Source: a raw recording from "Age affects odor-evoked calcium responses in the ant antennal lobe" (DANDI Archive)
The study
The authors image odour responses in the antennal lobe of living clonal raider ants (Ooceraea biroi), asking whether odour coding differs between young, nurse-like ants (about two weeks old) and older, forager-like ants (about two months). Ants received five general odorants or two alarm pheromones at 3% or 48% in paraffin oil, or the solvent.

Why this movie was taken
It is one recording of many, not chosen for what it shows. An 18-day-old worker (clonal line B; ie1-DsRed, ObirOrco-QF2, 15xQUAS-GCaMP6s) was given 48% isopropanol, triggered from 2.4 to 7.4 s. Two-photon GCaMP6s reports calcium in Orco-positive olfactory sensory axons in the glomeruli. Right lobe; up is lateral, right anterior, though the picture may be rotated or mirrored. Top: mean of 4 planes 25-70 µm deep; bottom: 85-130 µm. Left: fluorescence, with separate contrast for each row; right: dF/F against the first 3 volumes (dark grey no change, brighter a rise, black a fall). 40 volumes, 1.21 s apart, 0-47.18 s; 0.385 µm per pixel. Only 8 of 33 planes are used, so some glomeruli are missed. Planes were aligned in x and y only: depth shifts can cause flicker or lobe-wide mottling, and bleaching slow dimming.

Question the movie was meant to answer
Does calcium in the glomeruli change around the isopropanol stimulus, and if so where, when and for how long?

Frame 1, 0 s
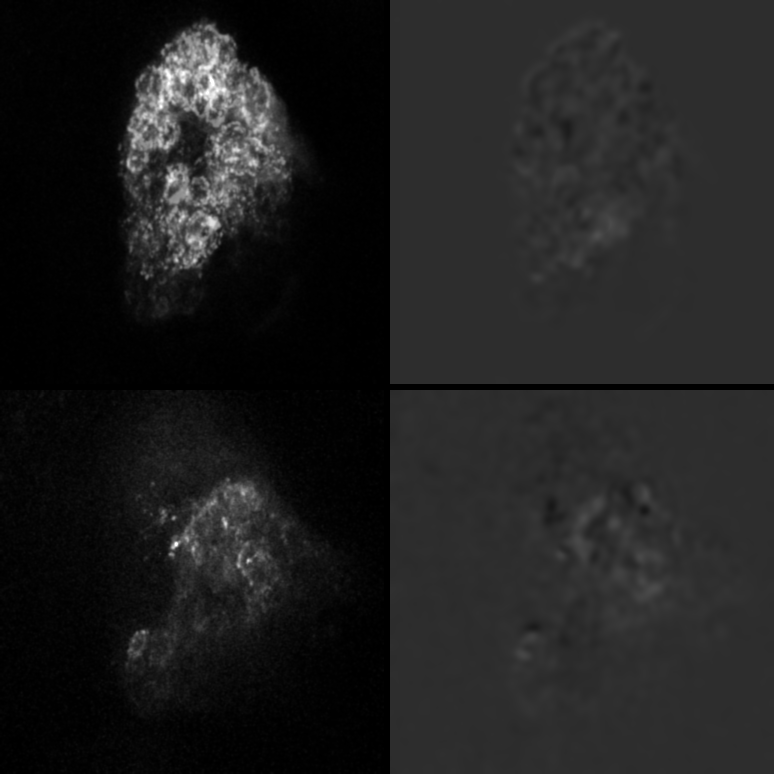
The filmed tissue is the ant's antennal lobe, the first olfactory relay in the brain. Olfactory neurons in the antenna send axons here and sort them into glomeruli; from work in ants and other insects, each glomerulus is thought to collect neurons sharing one odorant receptor. When an odorant opens the receptor-Orco channel, spikes travel to the terminals, calcium enters and transmitter is released. GCaMP6s reports that presynaptic calcium, while the projection neurons and local interneurons that receive and shape the message are unlabelled. The experiment asks which terminals isopropanol recruits, from 2.4 s.

For now the axons are at rest, before the odour. In the shallow planes, resting fluorescence outlines dozens of packed glomeruli, many with brighter rims than cores, as expected if the sensory axons branch mostly in the outer shell. They surround an unlabelled centre, probably occupied by processes of other neurons. The deeper planes show a dimmer cluster and a small separate glomerular group toward the medial side.

dF/F is nearly flat, as it must be in a volume that belongs to its own baseline. A faint rise in the medial part of the shallow lobe could be spontaneous activity, but paired rises and falls along deep glomerular edges suggest slight movement. No glomerulus is clearly active.

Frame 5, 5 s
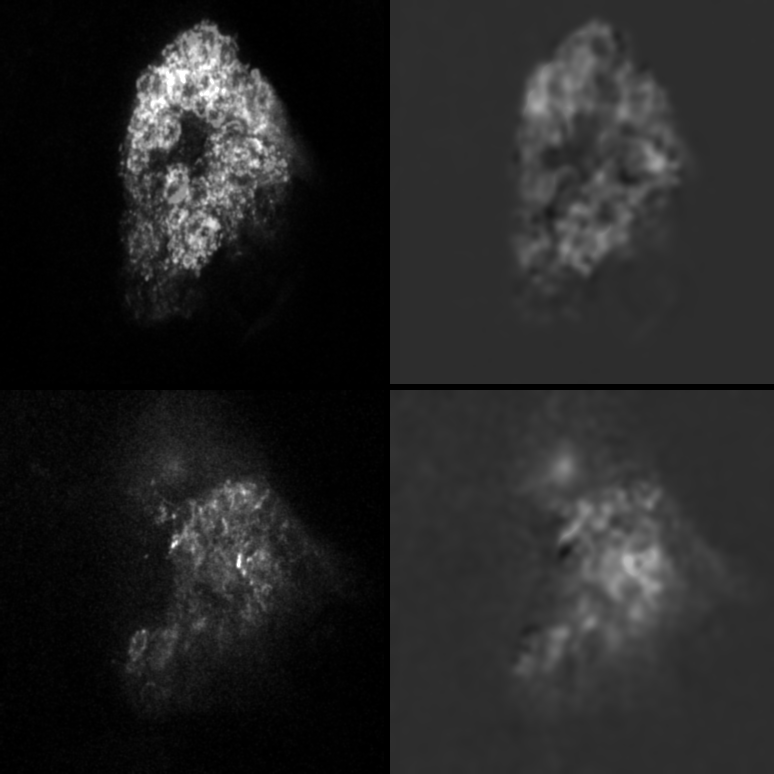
Calcium is beginning to enter the sensory axon terminals, as isopropanol-driven spikes arrive from the antenna. The axons stay near baseline until the trigger. About 1.2 s after it, the posterolateral shallow glomeruli gain nearly 20%, a diffuse spot in the deep planes lateral to the main cluster gains about half, and the deep cluster itself gains about 10%. By 5 s the response is widespread: almost half of the shallow lobe is more than 20% above rest, most strongly at the anterior margin and in the posterolateral group, and the deep cluster has gained about a third. The diffuse spot lies roughly beneath the posterolateral group, so it may be out-of-focus light from active terminals outside these planes.

How many glomeruli the odour truly recruits is uncertain. Deep glomerular rims change pattern, so a small depth shift probably adds to the rise. Yet a short fibre-like segment in the deep cluster, already in view before the odour, is about 75% brighter by 5 s, as an axon filling with calcium would be. GCaMP6s is also slow, so the signal lags the spikes.

The medial rise at 0 s had reversed by 2 s, so it was probably flicker rather than spontaneous activity.

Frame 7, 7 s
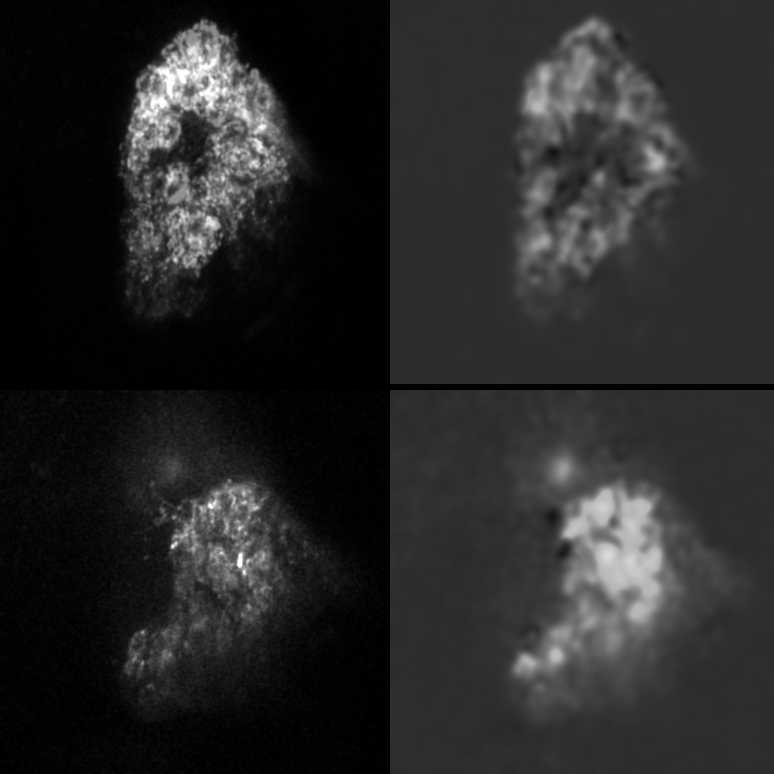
The deep sensory terminals are still accumulating calcium as isopropanol keeps their axons firing, since the odour is on until 7.4 s. Between 5 and 7 s the deep cluster climbs from about a third to nearly 90% above rest: the rise begins in its anterior middle, extends laterally, and fuses into compact, glomerulus-sized patches. Because GCaMP6s decays slowly, sustained spiking would add up in this way. The small posteromedial group joins with two bright spots by 6 s; in another isopropanol trial of this ant the same places brighten, so they are probably responding terminals.

Not all of this gain need be calcium. One of those spots lies against a darkened glomerular rim, the deep cluster's posterior edge also darkens, and in the shallow lobe parts of the glomeruli around the unlabelled centre fall below baseline while others rise. Brain movement in depth could add such paired changes to a real response.

The diffuse lateral spot, already strong at 5 s, climbs only slowly now, in step with the shallow posterolateral group, which suggests a faster, steadier response in those terminals than in the deep cluster. Whether the signals fall after odour offset will help separate response from drift.

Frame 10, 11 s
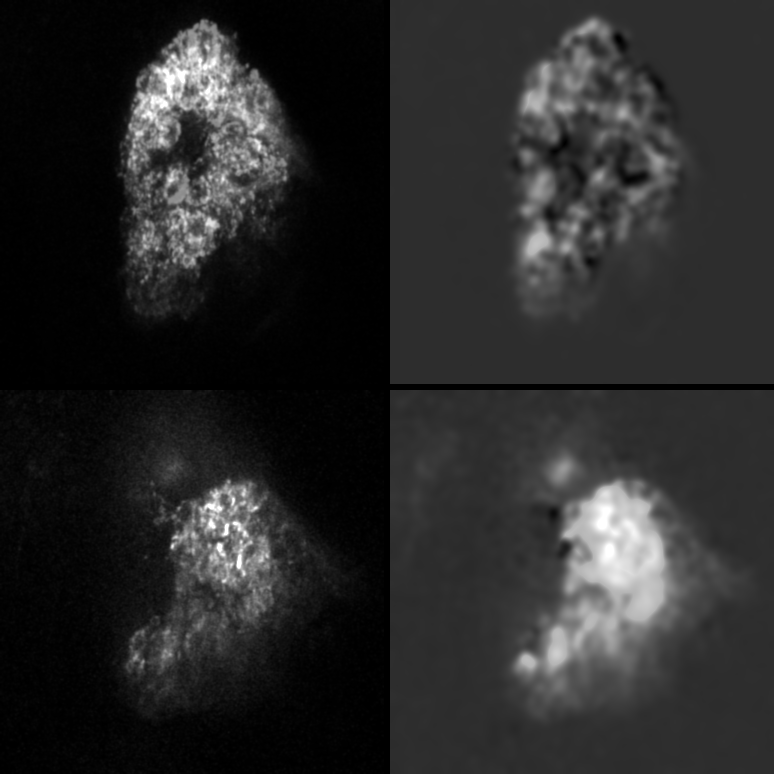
The odour has been off since 7.4 s, yet calcium in the deep cluster is probably still high and rising: dF/F there has doubled since 7 s, to about 175% above rest at 11 s. Isopropanol lingering at the antenna could keep the axons firing, and GCaMP6s lags. Another isopropanol trial in this ant lit up the same deep territory with similar timing, while an alarm-pheromone trial in it did not, so displacement alone is an unlikely cause. The two may combine, though. Several coarse, winding axon-like segments now shine where one short piece was visible at 7 s; they may be active axons, and movement in depth probably helps decide which of them are in view.

Movement is clearer in the shallow lobe. Its glomeruli break into fine rises and falls, and the anterolateral margin darkens; these patches are smaller than glomeruli, which fits movement better than inhibition of the terminals. Beneath that mottling the posterolateral group stays raised, and a compact posteromedial patch, climbing since about 5 s, levels off at roughly double its resting signal, a slower response than its lateral neighbours'. The diffuse deep spot peaks at 10 s, then dims slightly, possibly the start of recovery, but one volume cannot show that.

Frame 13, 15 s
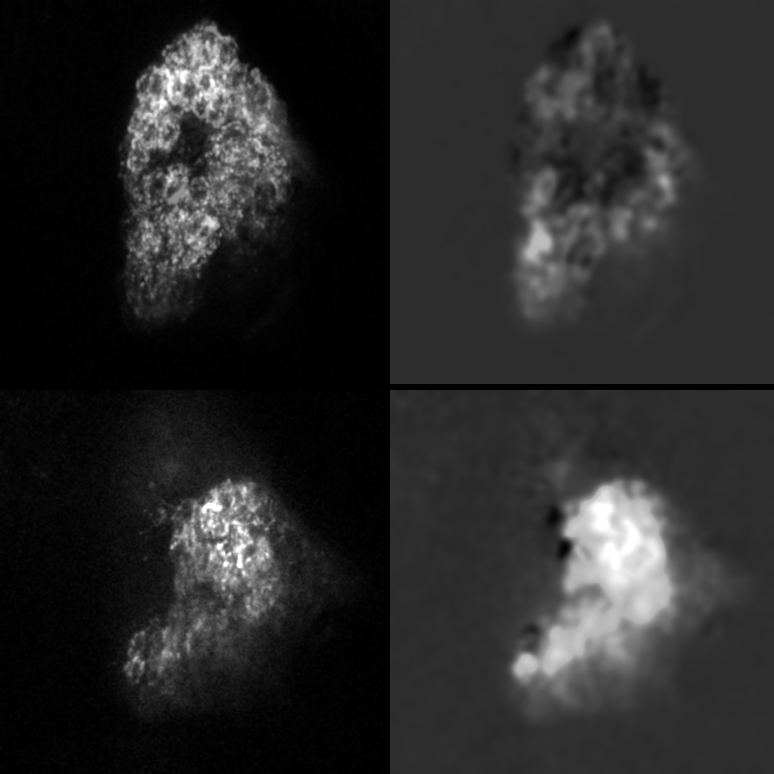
Two groups of terminals now behave differently. The posterolateral ones are probably recovering, as isopropanol leaves their receptors, spiking stops and calcium is pumped out. The diffuse deep spot, after its peak at 10 s, falls through 12 and 13 s to about a quarter of that peak by 15 s, and the shallow group above it weakens in step, supporting the idea that the spot is light from those or closely neighbouring terminals. This response began about 1 s after the trigger and stays above half of its peak for less than 10 s.

The deep cluster does not recover. It is now about three times as bright as at rest, and its elevation spreads along the posteromedial band. Displacement does not explain this well: by 13 s the shallow lobe has lost its fine mottling and regained nearly its resting structure, yet the deep signal is still growing. Its axons probably hold calcium or keep firing well past the odour, as some fly olfactory axons also do (PMC5960692). The dark spots on the posterior edge show that the deep tissue has still moved a little.

In the shallow lobe, lateral glomeruli dim while medial ones, including the compact posteromedial patch, stay raised. That split probably reflects early and late responders, though a slight tilt could exaggerate it.

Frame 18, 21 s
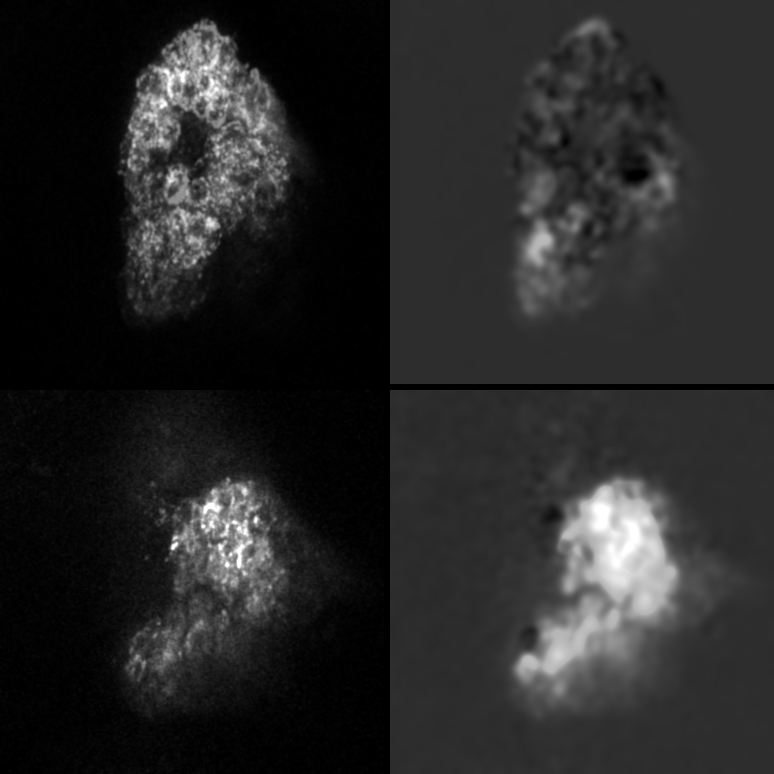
The posterolateral terminals have probably finished recovering, with their calcium cleared after isopropanol left. Their shallow group sinks close to baseline by about 17-18 s, shortly after the diffuse deep spot beneath it faded. The agreement supports a shared response, but the whole lateral half of the shallow lobe dims too, so displacement or bleaching may hasten the fall.

The deep cluster peaks near 16 s and is still almost as high at 21 s, more than 13 s after odour offset. GCaMP6s lag alone is unlikely to explain that, so calcium entry probably continues, through lingering isopropanol or self-sustained firing, or calcium is cleared slowly from these axons; the recording cannot say which. The end of the band nearest the posteromedial group is weaker, perhaps some calcium clearing there first.

At 21 s the brain probably shifts again. Bright fibre fragments replace a dark spot on the cluster's posterior edge, just as a glomerulus-sized dip sharpens near the raised anterior patch in the shallow lobe. That timing favours movement over inhibition of those axons, but it leaves the cluster's overall brightness unchanged. The compact posteromedial patch persists, slightly weaker, at about twice its resting signal, a slow response like the deep cluster's.

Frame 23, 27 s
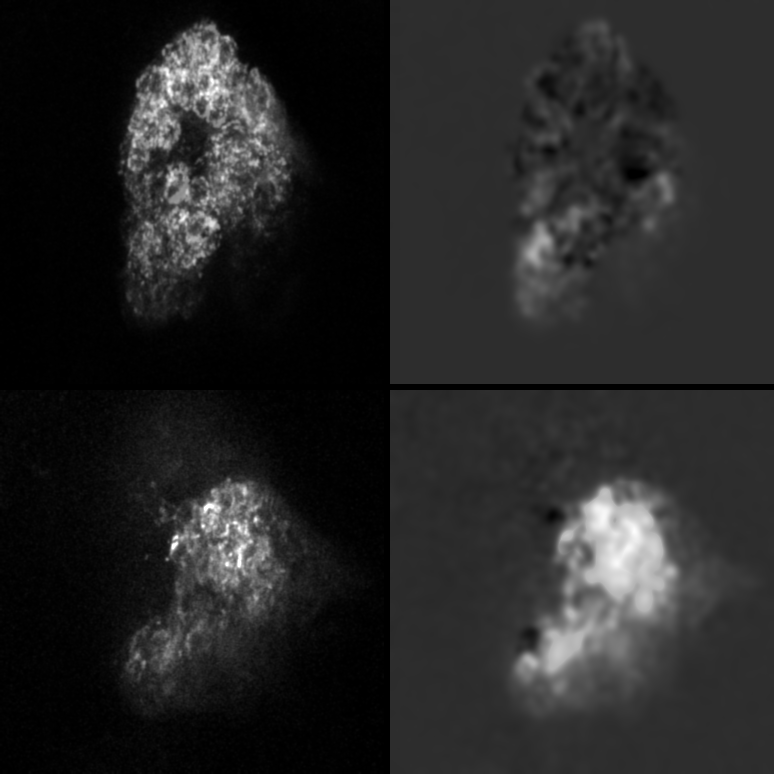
The deep sensory terminals are now probably clearing calcium, slowly and unevenly. From 21 to 27 s the deep cluster falls from nearly 200% to about 165% above rest, and the band joining it to the posteromedial group loses a larger share, breaking into separate patches with low gaps between them. Nearly 20 s after odour offset, GCaMP6s decay alone is too fast to explain such a slow decline, so lingering isopropanol, continued firing or slow calcium clearance probably stretches it. Bleaching is a poor explanation, because the shallow lobe as a whole stays near its resting level meanwhile. Coarse fibres remain in view in the cluster and at its posterior edge, so a small displacement may still alter its outline.

In the shallow lobe the lateral response is over and movement shows through: lateral glomeruli darken while medial ones lighten around 23-24 s, then the contrast eases. By 27 s one medial glomerulus shows a clear bright rim and dark core, as a slightly different optical section would reveal. The compact posteromedial patch weakens further, in step with the deep cluster, and the anterior dip persists. No new glomerulus is convincingly recruited.

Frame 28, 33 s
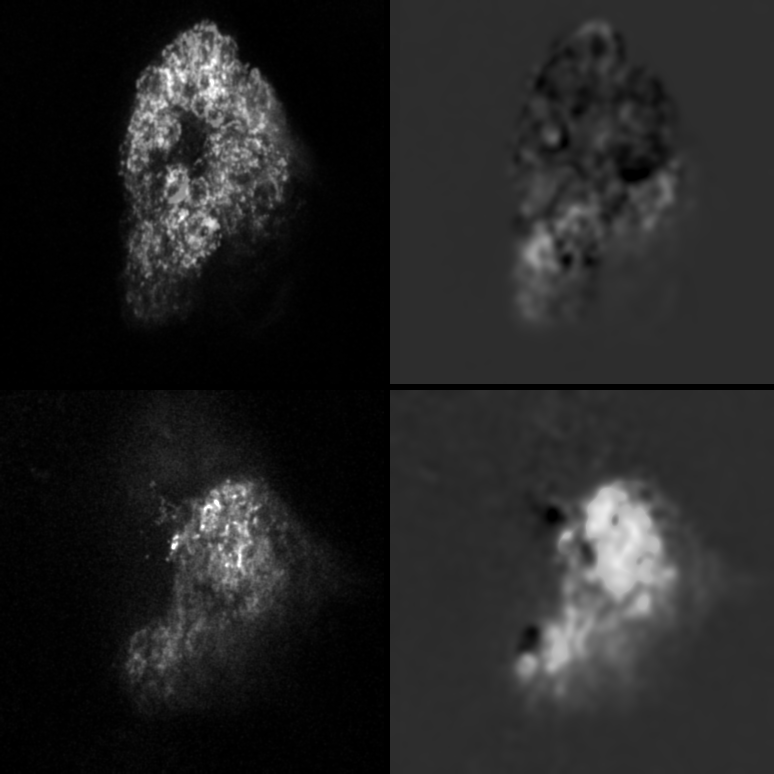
The deep sensory terminals are still slowly losing calcium: the cluster falls from about 165% to 135% above rest between 27 and 33 s, shrinks slightly and gains small dark pits, while its band toward the posteromedial group thins, mostly by 33 s. This is far too slow for GCaMP6s decay alone, and the shallow lobe as a whole holds its resting level, so bleaching is not the main cause either. The compact posteromedial patch declines alongside, which fits a shared prolonged response that is running down. The posterolateral terminals show no second response.

The brain also makes another small movement. The shallow anterior dip nearly vanishes at 28-29 s, returns at 30 s and is sharp again by 33 s, while fine texture across the lobe smooths and then becomes mottled again. Inhibition confined to one glomerulus would not explain that shared timing; tissue moving out of and back into the same planes would. At 33 s a paired bright and dark edge also appears on a glomerulus beside the unlabelled centre, as a displaced rim would produce.

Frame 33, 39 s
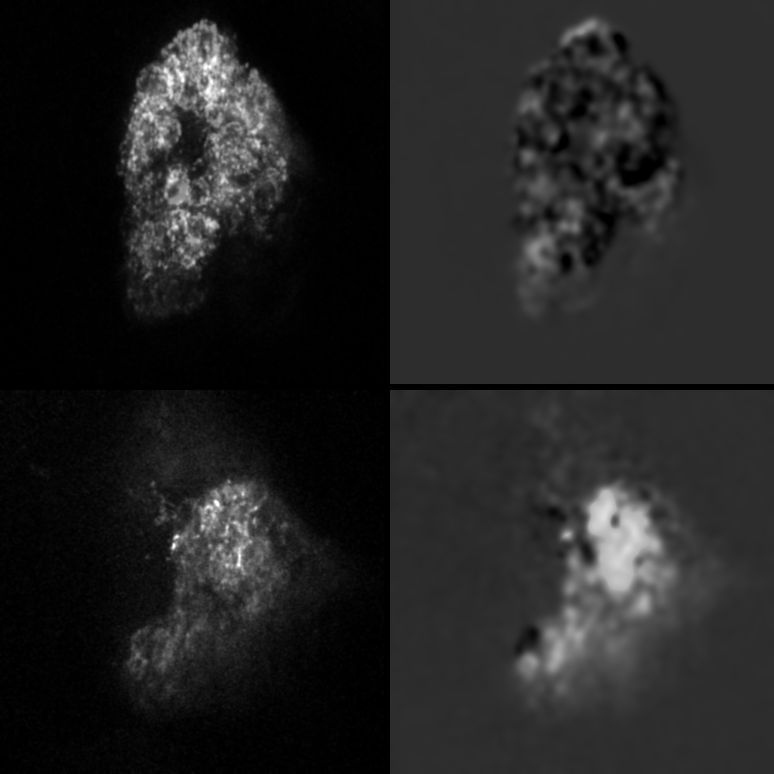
The sensory axons show no sign of new odour-driven firing, and the prolonged deep response keeps running down. The deep cluster falls from about 135% to 105% above rest, shrinking from its anterior edge, and its posteromedial band breaks into thinner, dimmer patches. The compact posteromedial patch fades by nearly half over the same seconds and becomes mottled with its surroundings. Such parallel decline in two separate places fits calcium leaving slowly responding terminals; the shallow lobe as a whole changes by only a few per cent, so bleaching is a minor part.

The brain is probably also shifting back and forth in depth. In the shallow lobe, mottling deepens at 35 s, eases at 36 s and returns more strongly by 39 s. Over the same period the medial glomerulus loses its clear rim-and-core outline, the anterior dip widens, and a thin bright crescent stands at the lateral tip beside dark patches. Glomerular anatomy cannot reorganise in seconds, so these terminals are probably being cut at another level rather than inhibited. The dark spots along the deep cluster's posterior side largely remain, as displaced bright fragments would leave them.

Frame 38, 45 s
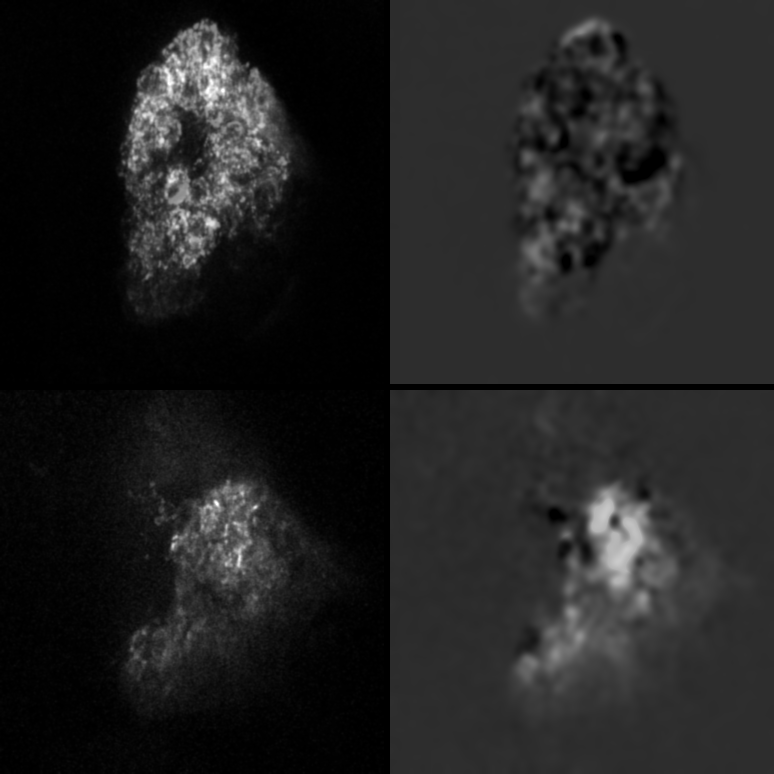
The deep sensory axons show no renewed firing, and their calcium continues to fall toward rest. The deep cluster drops from about 105% to 70% above rest, having passed half of its peak at about 39 s, more than 30 s after odour offset. It loses signal mostly at its edges, and by 45 s its fused elevation has thinned into curved strands around a dark pit. The strands may be the axons with the most calcium left, while the pit and other dark spots suggest fibres that have slid out of the planes. The compact posteromedial patch fades further with it, to about 20% above rest.

At the cluster's posterior edge, the bright fragment fades by 41 s and gives way to a dark spot at 42 s, reversing the swap seen at 21 s, while the dark rim of the posteromedial group weakens by 45 s. Movement explains opposite changes in neighbouring tissue better than inhibition does.

The shallow lobe has not returned to its starting position: its anterior dip stays sharp, so any return is incomplete or tilted. The posterolateral terminals stay quiet, so their early response remains a single, brief event beside the long deep one.

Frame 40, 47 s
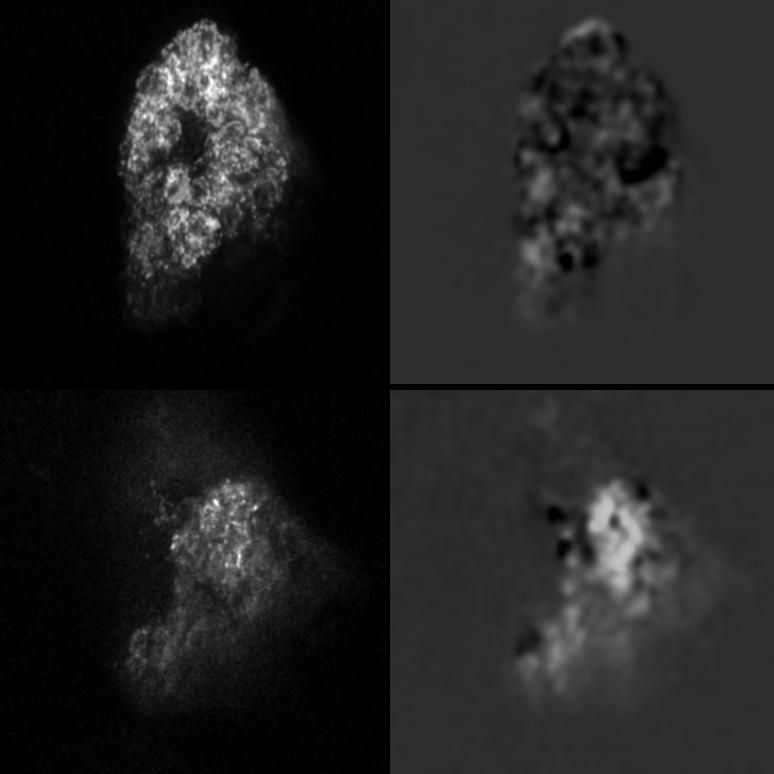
The sensory axons show no renewed firing as the recording ends, nearly 40 s after odour offset, and the deep response has not fully recovered. The cluster is still about 65% above rest, roughly a third of its peak, and its strands keep their shape. In the shallow lobe, tissue along the medial margin darkens at 46 s and partly recovers by 47 s. GCaMP6s in one set of terminals would be unlikely to fall and rebound so fast, so a brief brain shift fits better than inhibition. The anterior dip stays, and the posteromedial group's dark rim is still present, so the tissue is not quite back at its starting depth.

Overall, isopropanol probably drives two kinds of terminal response. The posterolateral terminals rise about 1 s after the trigger and recover within roughly 10-15 s; the deep cluster and the posteromedial patch rise more slowly, peak or level off after offset and decline over tens of seconds. Another isopropanol trial in this ant repeats both, and alarm pheromone in the same ant evokes neither. Displacement blurs the size of the deep response and the outlines of glomeruli, and without a solvent trial the share due to the odour itself cannot be measured exactly.

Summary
In the antennal lobe, olfactory sensory axons gather into glomeruli. From other work, each glomerulus is thought to serve one receptor type; odour-driven spikes bring calcium into the terminals and release transmitter. At 0 s these axons rest, outlining packed glomeruli around an unlabelled centre. At 3.6 s, about 1.2 s after the trigger, dF/F rises in the shallow posterolateral group, in a diffuse spot beneath it and weakly in the deep cluster. By 5 s almost half of the shallow lobe has gained more than 20%. The spot peaks at 10 s, after odour offset (7.4 s), and falls to a quarter of that by 15 s; the shallow group nears baseline by 17-18 s.

The deep cluster is slower and larger. It triples its resting signal by 15 s, peaks near 16 s, stays high past 21 s, passes half of its peak at about 39 s and is still about 65% up at 47 s. A compact posteromedial patch in the shallow planes is also prolonged, doubling by 10 s and ending about 25% up. Paired rises and falls and lobe-wide mottling show that the brain also shifted in depth, which alters outlines and fine structure. No renewed firing is evident.

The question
Largely answered: yes. Calcium probably rises in the posterolateral terminals within about 1-3 s of the trigger and recovers over roughly 10-15 s. In the deep cluster it rises from about 3.6 s, keeps rising after offset and declines over tens of seconds. Displacement is unlikely to be the main cause: at 13 s the shallow lobe had regained nearly its resting structure while the deep signal was still growing. A second isopropanol trial in this ant gave the same deep map and a slow decline, almost to rest, and two other young ants given isopropanol also showed large, long deep rises. Alarm pheromone (4-methyl-3-heptanol) in this ant, and ethanol in an older one, gave no such rise. The exact size stays uncertain because depth motion is uncorrected, the number of glomeruli is unknown because planes are omitted, and no solvent trial was compared.

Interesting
1. The deep cluster stays raised nearly 40 s after offset, while the posterolateral terminals recover in seconds. Isopropanol may linger at some receptors, or some axons may keep firing or clear calcium slowly (fairly confident in the response, unsure of the cause). In flies, some olfactory axon responses also outlast the odour (PMC5960692). Recording spikes from the antenna while monitoring odour concentration, and varying pulse length, would separate these.

2. One glomerulus just medial to the unlabelled centre has a smooth, filled patch, whereas many neighbours look granular with bright rims (0, 11 and 21 s). Its signal stays within about 3% throughout while the lobe as a whole rises and falls by over a quarter. Its axons may branch finely and ignore isopropanol, or the detector may have saturated there; I am sure of the texture and unsure of the cause. Repeating at lower laser power would tell.

3. Coarse, winding segments shine within the deep cluster from 11 s onward. One segment was visible before the odour and brightened in place, as an axon filling with calcium would; others may have entered by movement (moderate confidence in a mixture). Tracing sparsely labelled axons, and checking whether the segments appear when the focus is deliberately moved without odour, would separate these.

